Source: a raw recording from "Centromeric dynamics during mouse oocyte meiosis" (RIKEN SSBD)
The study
A collection of confocal time-lapses of mouse oocytes in meiosis, on SUMO, PIAS ligases, Sgo2 and PP2A at centromeres, and on centromeric cohesion. This is one recording of many and was not chosen for what it shows.

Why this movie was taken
It films an oocyte expressing mNeonGreen-PIAS1(dn), the dominant-negative C350S form of this SUMO ligase. Other movies in the set show the same fusion or mNeonGreen-CENP-C; the record does not say which serve as controls. Left panel: green is the PIAS1(dn) fusion, magenta is H2B-mCherry (chromosomes), as a maximum projection of 10 planes 2.7 µm apart, so depth is lost. Right panel: transmitted light, middle plane only. Field 30 µm, 0.068 µm per pixel; 59 frames about 15 min apart, 0 to 872.7 min. The stage at the first frame and any treatment times are not recorded. Field jumps are probably microscope re-centring. Images are smoothed, gamma 0.8, with fixed contrast per channel, so a weak channel can show mostly background; bleaching is uncorrected. One frame is missing and black.

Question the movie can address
Where is the PIAS1(dn) fusion over time, and how do the chromosomes behave in an oocyte expressing it?

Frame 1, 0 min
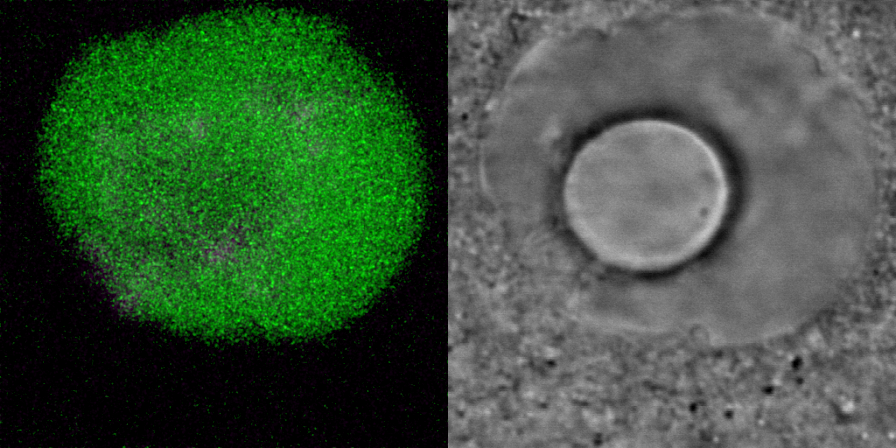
The oocyte is still in prophase of meiosis I, with its large nucleus, the germinal vesicle, intact; one frame cannot tell whether it is still arrested or already released. Its smooth nucleoplasm is sharply bounded from granular cytoplasm and surrounds one big round nucleolus. On release from arrest, a mouse oocyte normally breaks down this nucleus, condenses its chromosomes into 20 bivalents, aligns them on a spindle and separates homologues while expelling a polar body. Sister centromeres must stay joined until meiosis II, and Sgo2 with PP2A protects the cohesin there from separase.

SUMO ligases of the PIAS family help attach SUMO to target proteins, including at chromosomes and centromeres. The C350S fusion probably lacks that activity and competes with the oocyte's own PIAS, so the movie can ask where it goes and whether chromosomes still condense, align and separate.

At present PIAS1(dn) is strongly nuclear and almost absent from the cytoplasm, so import and retention are working and the envelope is a functional barrier. It is dimmer over the nucleolus, which probably largely excludes it; nucleoplasm above and below would fill in the projection. No centromeric foci stand out. H2B-mCherry shows only faint patches, some beside the nucleolus and one at the nuclear edge, consistent with decondensed chromatin, though the reporter may also be weakly expressed so far.

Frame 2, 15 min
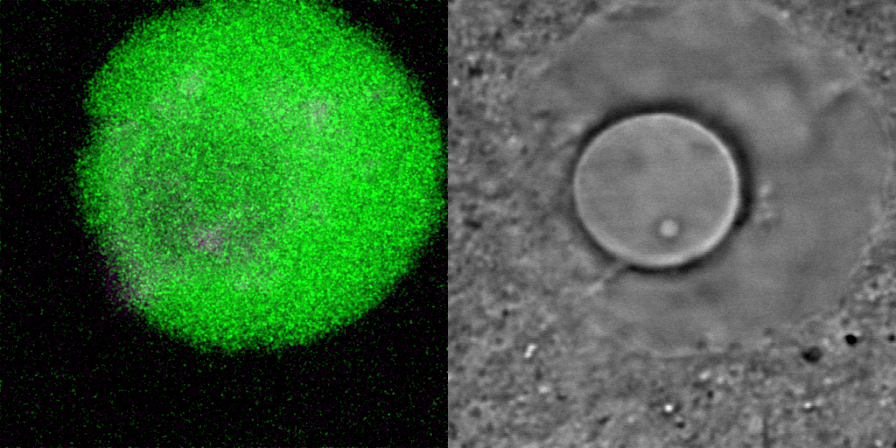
The oocyte is still in prophase and keeps concentrating PIAS1(dn) in its germinal vesicle, where the signal is clearly brighter than 15 minutes ago while the cytoplasm stays almost empty. Continued translation of the fusion, probably from injected mRNA, followed by import would explain this. A change in which part of the nucleus the image stack samples could also contribute. Because the fusion has not spilled out, the envelope still works as a barrier. Its outline is softer on the nucleolar side in transmitted light; a shift in focal plane would explain this, though an early change at the envelope is also possible, so a working barrier does not show that the oocyte is still arrested.

The nucleolus stays large, round and poorer in PIAS1(dn), so it has not begun to disassemble; the small round inclusion now seen in it may simply have come into focus. H2B-mCherry patches stand out slightly more in much the same arrangement, without the compact bodies expected of condensed bivalents. PIAS1(dn) still forms no obvious centromeric foci.

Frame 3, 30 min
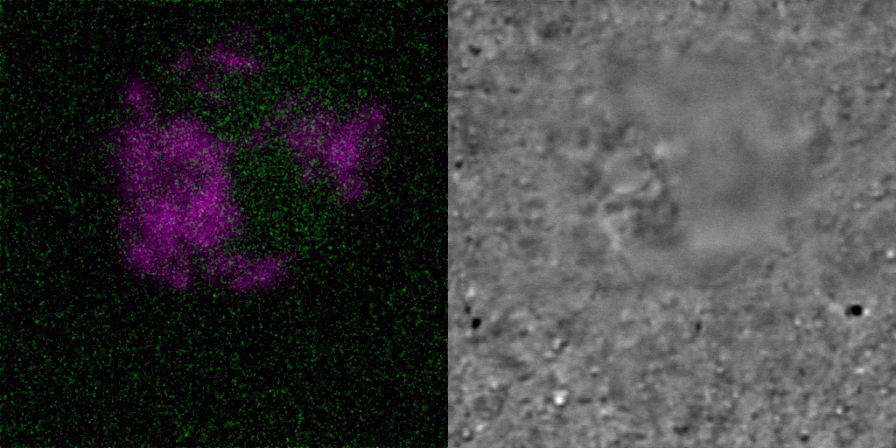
The oocyte has resumed meiosis: within these 15 minutes the barrier of its germinal vesicle has failed. PIAS1(dn) has lost its nuclear concentration, leaving only a faint excess where the nucleoplasm was. Its nuclear level fell roughly 15-fold, and spreading from a nucleus about 26 µm wide into a typical mouse oocyte would dilute it about as much, so no degradation is needed. The nucleolus has lost its round form, with only irregular material near its former place. The smooth zone persists without a sharp outline in the imaged plane, so cytoplasmic granules have not yet filled it; membrane may still surround it out of focus. Rising Cdk1 activity probably drove this by dismantling pores, lamina and nucleolus.

H2B-mCherry now marks distinct chromatin masses, the largest near the former nucleolus and others scattered around the old nuclear area. Condensation probably concentrates the histone, although more reporter and the loss of overlying PIAS1(dn) signal may help. Individual bivalents are not resolved, and PIAS1(dn) shows no clear enrichment on chromatin or at centromeres; a weak bound pool could be missed.

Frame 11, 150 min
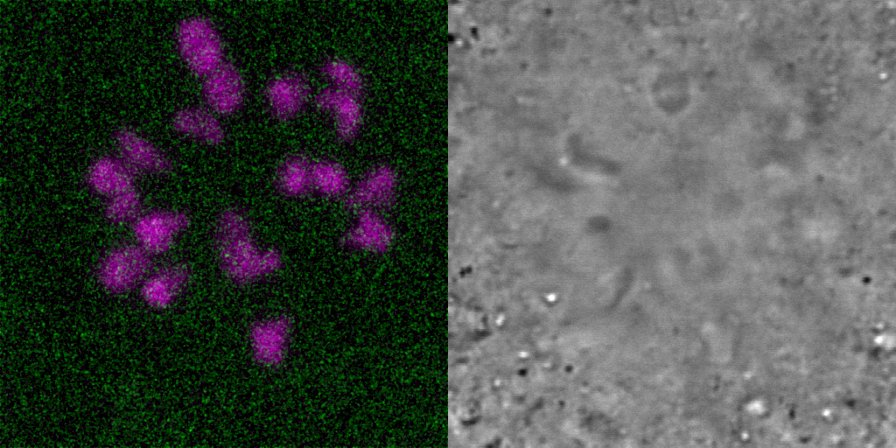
The oocyte has entered prometaphase I. Its chromatin had resolved into separate compact bodies by about 90 min, and roughly 18 are now distinguishable, close to the 20 bivalents expected once overlap is allowed for. Condensin and topoisomerase II probably drive this resolution, so PIAS1(dn) has not blocked condensation.

As they resolved, the chromosomes also moved outward: the area they occupy widened from about 16 µm across at 45 min to about 21 µm at 90 min, and its centre emptied. Since then the bivalents have only drifted. In other mouse oocytes, chromosomes surround a microtubule mass before the spindle becomes bipolar; growing microtubules may be pushing them outward here, but none are labelled. Non-alignment two hours after breakdown is not yet a defect.

A wrinkled membrane ringed the clear zone at 60 and 75 min and faded over the next half hour, long after PIAS1(dn) had escaped. The barrier therefore failed before the membrane dispersed, as in other oocytes, where pores become leaky while the envelope still looks intact (PMC7028370).

PIAS1(dn) is diffuse and has roughly doubled since 60 min, probably through continued translation, with no convincing chromosomal or centromeric foci.

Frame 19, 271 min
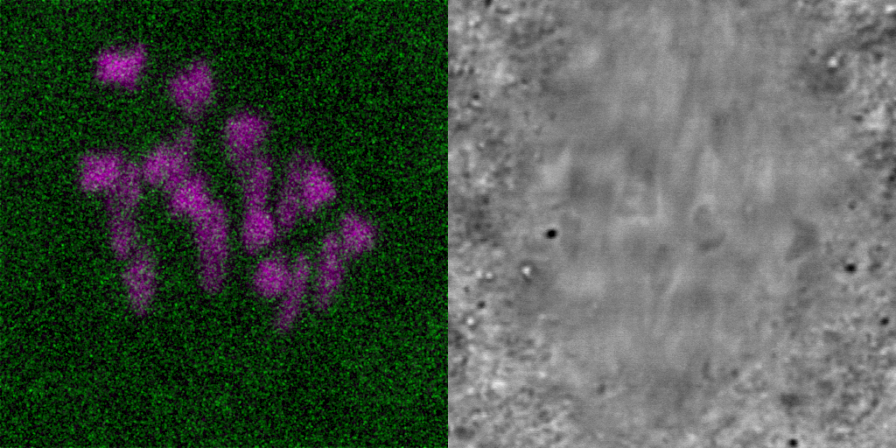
The oocyte is building a bipolar spindle, and its bivalents are coming under directed force. They still lay loosely around a sparse centre at 166 min. By 196 to 211 min some occupied that centre and several had become narrow rods sharing one long axis, and more are stretched now, some into apparent chains where neighbours overlap. Microtubules are unlabelled, but faint streaks run along the same axis through a broad zone that keeps granules to its flanks, as a spindle would. Microtubules probably pull homologous kinetochores toward opposite poles while chiasmata, held by arm cohesion, resist; some attachments may still be lateral.

Congression is incomplete: bivalents remain scattered along the axis and several are still compact, perhaps unstretched or tilted in depth. About four hours after breakdown, this is within the usual range for mouse oocytes, so it shows no clear PIAS1(dn) effect.

PIAS1(dn) keeps brightening diffusely, without persistent centromeric foci or visible spindle enrichment.

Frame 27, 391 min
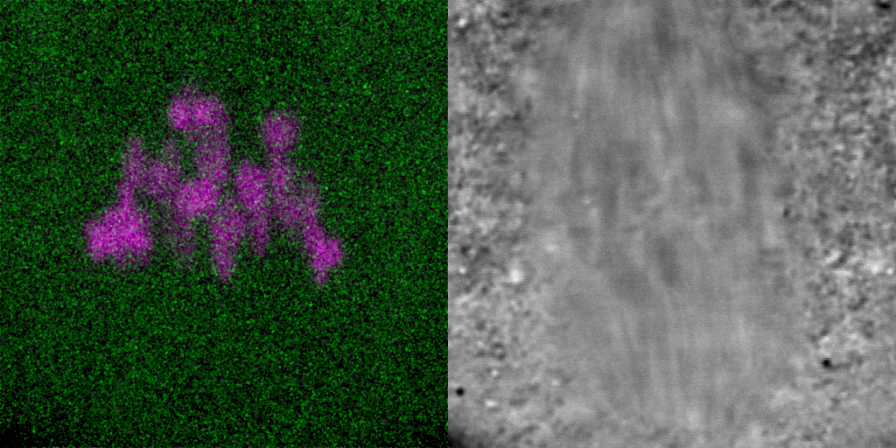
The oocyte is gathering its bivalents toward the middle of the spindle, but they have not yet formed a tight metaphase I plate. Outlying bivalents still sat toward both poles at 316 min. Most of the gain came by 346 min, when their spread along the spindle axis fell from about 18 to 13 µm; it widened again to about 16 µm at 361 min before returning to 12 to 13 µm, so congression is not a steady advance. Polar ejection forces and kinetochore motors probably push and pull them inward, while error correction replaces faulty attachments. Many bivalents are drawn out along the axis, consistent with opposing pulls resisted by chiasmata, and no homologues clearly separate.

Fine streaks now run along a long granule-free zone, strengthening the case for a bipolar spindle. The cell edge has entered the field, perhaps through spindle migration, though re-centring could explain it.

Six hours after breakdown, the loose alignment could be slow congression. It is not peculiar to PIAS1(dn): an oocyte of the same set expressing CENP-C instead is also loosely aligned at a similar time. PIAS1(dn) remains diffuse, slightly brighter and without centromeric foci.

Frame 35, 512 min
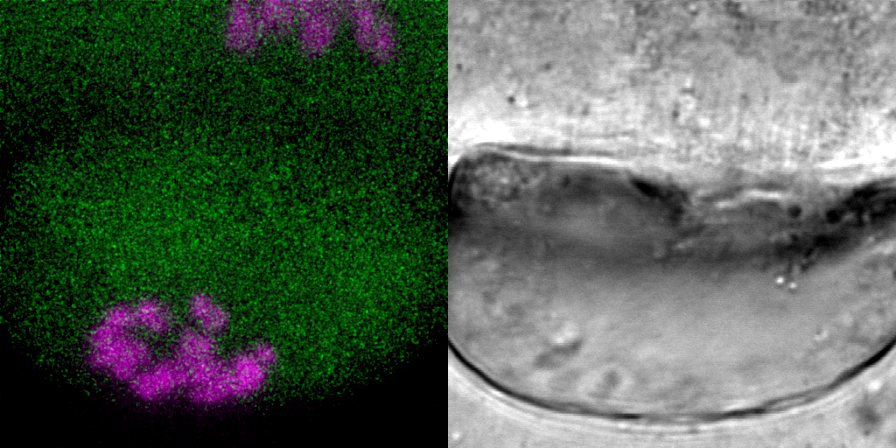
The oocyte has completed the decisive step of meiosis I: it separated its homologues and pushed one set into a polar body. By 436 min most bivalents had formed a compact plate, with one flank lagging toward the cortical pole; by 466 to 482 min that flank had joined a single arched, slanted plate. The chromosomes also came closer to the cortex, from about 20 µm at 391 min to 15 µm at 466 min, which re-centring cannot explain, so the spindle did migrate.

The sets were still together at 482 min and far apart at 497 min, so anaphase probably began close to or within that interval, a little over 7.5 hours after breakdown, a usual time for mouse oocytes. APC/C probably freed separase to cut arm cohesin, while spindle elongation drove the sets roughly 20 µm apart. At 497 min both sets keep the slant of the plate, with the same flank cortexward, so the late-aligning bivalent probably divided with the rest. No laggards are visible between the sets.

Membrane now separates a broad polar body from the oocyte, though full abscission is unproven. PIAS1(dn) enters the polar body diffusely, without chromosomal foci. Expressing it has not prevented homologue separation; sister cohesion cannot be judged, because chromatids are unresolved and the oocyte's set is partly out of view.

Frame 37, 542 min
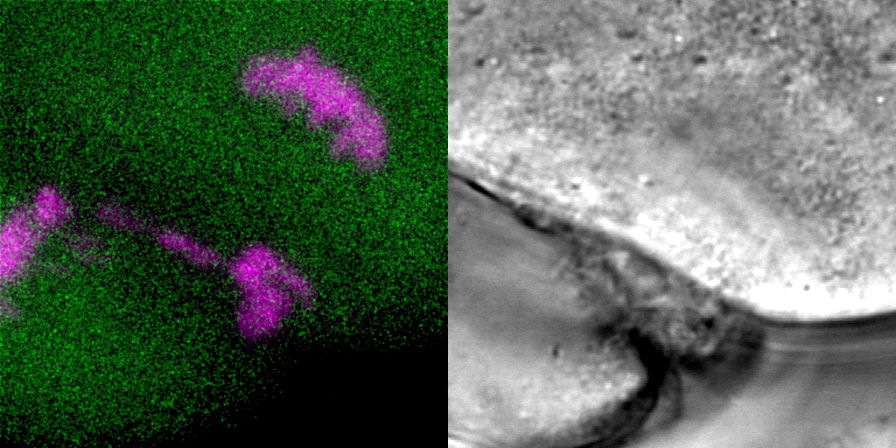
The oocyte and its polar body are now handling their chromosomes differently. The oocyte gathers its set into one compact, curved band about 11 µm long. The chromosomes stay condensed and no nucleus re-forms, as expected when a mouse oocyte passes straight into meiosis II, but a metaphase II plate is not yet established.

In the polar body, the set that sat together near the outer cortex breaks up by 527 min, with clumps spreading toward the interface with the oocyte. By 542 min it forms two main masses, linked by a thin, interrupted strand lying along that interface. The polar body also folds into a granular wedge beside its larger part, so contractile deformation or fragmentation may be dragging its chromatin apart; remnant spindle forces are another possibility. The gap at 512 min argues against lagging homologues, and unresolved chromatids leave sister cohesion untested.

The oocyte margin looks smooth beside the polar body, so cytokinesis has advanced. PIAS1(dn) stays diffuse without centromeric foci.

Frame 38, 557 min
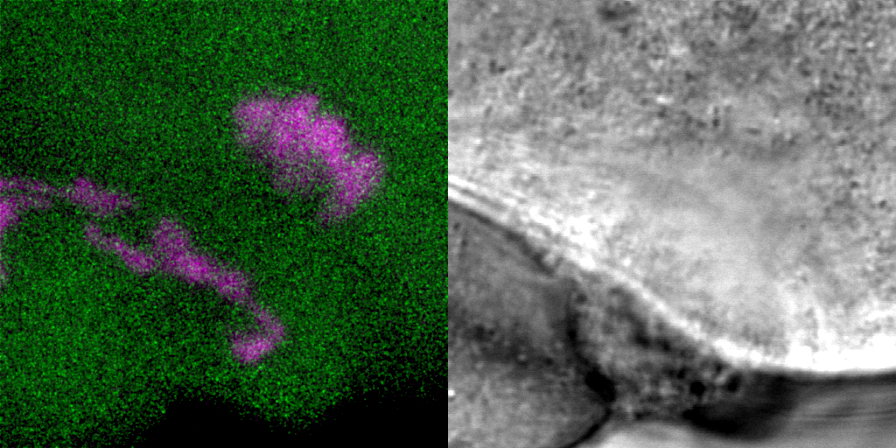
The polar body keeps pulling its chromatin apart, while the oocyte holds its own set together. Over these 15 minutes the polar body's compact mass near the interface, probably with part of the strand beside it, has drawn out into a knotted chain about 14 µm long including a terminal hook. A gap now separates it from the chromatin farther along. A sharper dark border divides the granular wedge from the smoother lobe, but the chain runs along the interface with the oocyte, and only the hook lies clearly over the wedge. The polar body may therefore be fragmenting, yet it is not shown that each fragment takes chromatin: depth is lost, and the membrane is seen in one plane. Squeezing against the oocyte or leftover spindle forces could also stretch the chromatin.

The oocyte's band keeps its 11 µm length but has straightened and thickened, perhaps as chromosomes begin attaching to a forming meiosis II spindle; tilting could look the same. A smoother granule-poor zone between it and the polar body fits spindle material, new or left from anaphase. No settled metaphase II plate is evident, and PIAS1(dn) remains diffuse.

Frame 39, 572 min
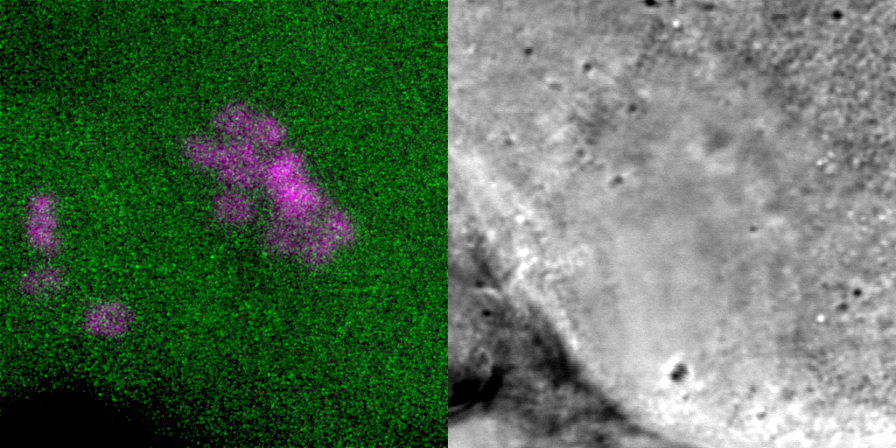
The oocyte is loosening its chromosome set instead of tightening it into a metaphase II plate. The thick band has opened into a lobed cluster, a dense middle and a broader far end, and one clump now lies apart on the polar-body side. The chromosomes remain condensed, so this fits prometaphase II, with microtubules pulling individual chromosomes as the second spindle assembles. A tilted view or a different depth range could exaggerate the spread. A broad granule-poor zone around the chromosomes and toward the cortex could hold that spindle, but microtubules are unlabelled. The clumps are not resolved into chromatids, so the loosening is not evidence that sister cohesion has failed.

The polar body's knotted chain is no longer seen; only three separate clumps remain in view. It may have broken up further, but both the field and focal plane have shifted, so some chromatin may simply be out of view. PIAS1(dn) stays diffuse, without chromosomal or centromeric foci.

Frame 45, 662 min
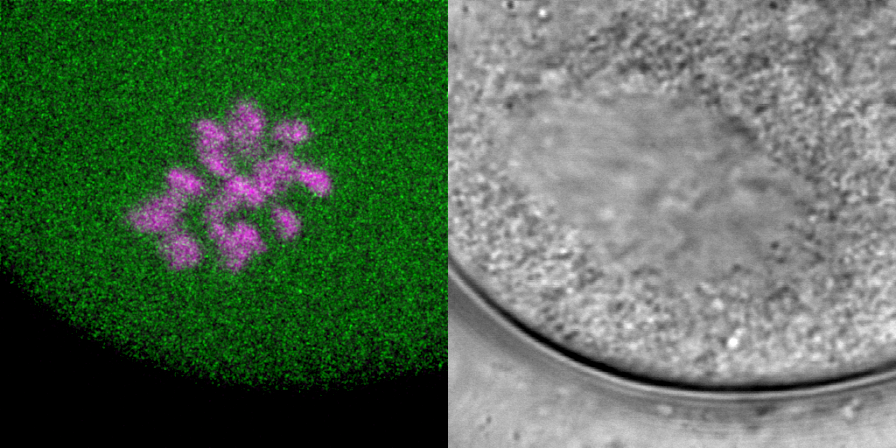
The oocyte has built what looks like a second spindle, but its chromosomes have not lined up on it, so it remains in prometaphase II. Within 30 minutes of 572 min the cluster opened into separate bodies. By 617 to 632 min they formed a loose ring-like array, and since then they have mainly rearranged, still covering roughly 12 by 9 µm. The granule-poor zone has become a well-bounded oval about 22 µm long, with fine streaks along it, as a bipolar spindle would look. Because that oval lies lengthwise in view, the rosette is probably not a plate seen face-on, although tilt could contribute.

Kinetochore-microtubule attachments are probably still being corrected. The opening itself need not mean damage: in an oocyte of the same set expressing CENP-C instead, the compact anaphase set also opens into a loose array and is still open four to five hours after anaphase. Weakened sister cohesion remains possible. About 15 bodies can be told apart at 647 min, no more than the 20 sister pairs expected, but overlap could hide single chromatids.

Polar body clumps reappeared at 587 and 602 min, so some chromatin was merely out of view at 572 min. The polar body then left view as the chromosomes shifted relative to it or the oocyte rotated. PIAS1(dn) remains diffuse.

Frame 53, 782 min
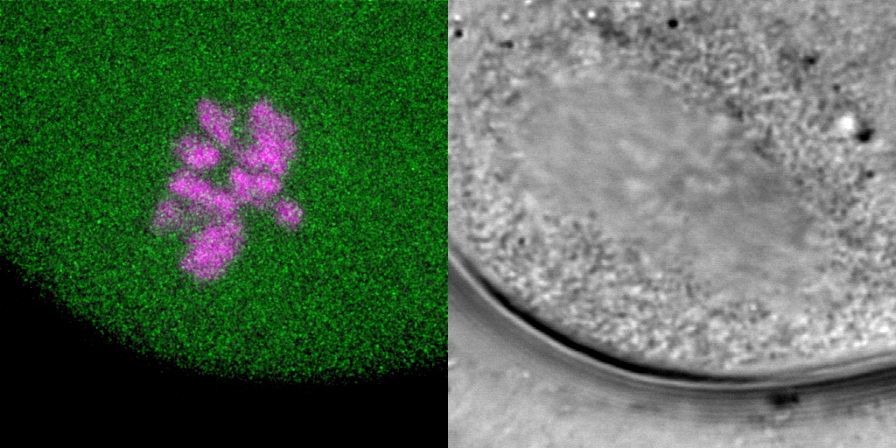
The oocyte partly aligns its meiosis II chromosomes but does not hold them in a tight plate. From 677 to 722 min the loose array narrowed unevenly into a ragged band, roughly 12 by 6 µm, running across the granule-poor oval as a plate would cross a spindle. By 737 min it had loosened, and it now has gaps, a tilted long axis and a body set apart at its margin. The oval keeps its shape and lies roughly parallel to the nearby cortex, so wholesale spindle collapse is unlikely.

Several bodies lie elongated along the oval, perhaps sister pairs pulled by opposing microtubules and still held by cohesin. Unstable attachments or some single chromatids could explain the recurrent disorder, with tilt exaggerating it, but chromatids remain unresolved.

About five hours after anaphase I, unsettled alignment is not unusual for this set: an oocyte expressing CENP-C instead forms a narrow band about three hours after anaphase, then reopens and is still loose at five hours. The disorder therefore cannot be assigned to PIAS1(dn), which remains diffuse without centromeric foci. Its level has stopped rising since about 660 min, so synthesis may now be balanced by loss or bleaching. No anaphase II begins, as expected before fertilization.

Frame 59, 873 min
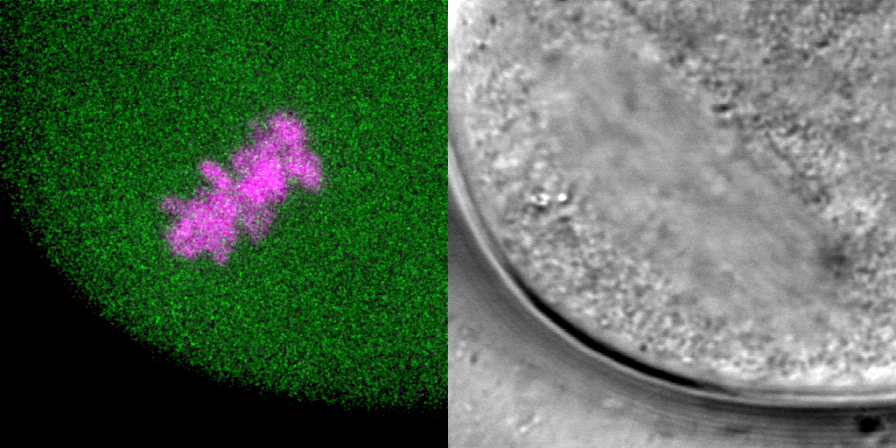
The oocyte ends the recording with its meiosis II chromosomes gathered across the spindle again, but the alignment remains changeable. By 797 min the open array had narrowed into a slanted band, which then bent. One body stood apart on one pole-facing side at 843 and 858 min, when the band was also ragged, and at 873 min it is no longer separate. The final band, about 11 by 5 µm, is the most compact since the set opened, yet still has projections, and 15 minutes cannot show that it will last.

The long, streaked, granule-poor oval persists at right angles to the band, fitting a bipolar spindle. Paired sisters under opposing pulls would regain alignment in this way, but it does not prove that cohesion is intact: in other mouse eggs with partly degraded cohesin, most single chromatids stay near the spindle equator, and scattered ones often return to it (PMC9858517). No anaphase II occurs, consistent with metaphase II arrest, which other work attributes to Emi2 restraining APC/C (PMC11811201).

PIAS1(dn) stays diffuse without centromeric foci. The unsteady alignment is probably not its specific effect, because an oocyte expressing CENP-C instead also narrows, bends and loosens its band at this stage.

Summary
A mouse oocyte leaves prophase arrest, separates homologues, then normally arrests at metaphase II with sister centromeres still joined. This one kept PIAS1(dn) in its germinal vesicle until 15 min. By 30 min the nuclear barrier had failed and the protein had mixed into the cytoplasm. The chromatin resolved into compact bivalents by about 90 min while spreading outward. From 196 min these stretched along a common axis, as expected when microtubules pull homologous kinetochores against chiasmata; the spindle is inferred from granule-free streaks. Most bivalents formed a plate by 436 min while one flank lagged; it joined the plate before anaphase.

The homologues were still together at 482 min and far apart at 497 min, and by 512 min membrane separated the polar body from the oocyte. The oocyte kept its chromosomes condensed, but opened its compact set from 572 min into a loose array. It partly aligned them by 722 min, lost order by 737 min and regained a ragged band by 873 min. No anaphase II occurred, consistent with metaphase II arrest, though stable alignment was never shown.

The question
The movie answers partly. Localisation is clear at this resolution: PIAS1(dn) is nuclear and poorer over the nucleolus at 0 and 15 min, then diffuse from 30 min. It brightens gradually, probably through continued translation, and levels off from about 660 min. It shows no convincing chromosomal or centromeric foci (150, 512, 873 min), although CENP-C foci are plain in the same set's other oocytes; a small bound pool could still hide in the diffuse signal.

Chromosomes condense (150 min), align loosely (391 to 436 min) and separate without visible laggards (512 min). Meiosis II alignment is unsteady (662 to 873 min). A CENP-C oocyte of the same set also opens its meiosis II array, aligns it and loosens it again, so this behaviour is not specific to PIAS1(dn). The record does not call those oocytes controls, and a few oocytes could not exclude a subtle effect. SUMO is unlabelled and sister chromatids are unresolved, so neither ligase inhibition nor centromeric cohesion can be judged.

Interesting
1. The oocyte's meiosis II chromosomes align, loosen and realign (722, 737, 873 min) within a persistent spindle-like zone. This may be ordinary attachment correction, since a CENP-C oocyte does much the same, or a few prematurely separated sisters. The fluctuation is fairly certain, its cause is not, and tilt may exaggerate it. Regained alignment cannot settle it, because single chromatids can also return to the equator (PMC9858517). Comparing PIAS1(dn), wild-type PIAS1 and uninjected oocytes with centromere and tubulin labels and chromosome spreads would test this.

2. The polar body disperses its chromatin within an hour of anaphase, drawing it into a chain along the oocyte interface by 557 min. In a CENP-C oocyte the polar body's set, partly in view, stayed compact for over an hour and a half. Fragmentation, squeezing or leftover spindle forces could do this. Dispersal is clear, the mechanism is a guess. Membrane and microtubule labels, or mild actomyosin inhibition after extrusion, would separate these.

3. The nucleus releases PIAS1(dn) by 30 min, yet a wrinkled membrane still rings the clear zone at 60 and 75 min. Pores or lamina may fail well before the membrane disperses, as in other oocytes (PMC7028370). The order is fairly certain, although one optical plane shows the membrane. Nucleoporin, lamin and membrane markers imaged every minute would test it.

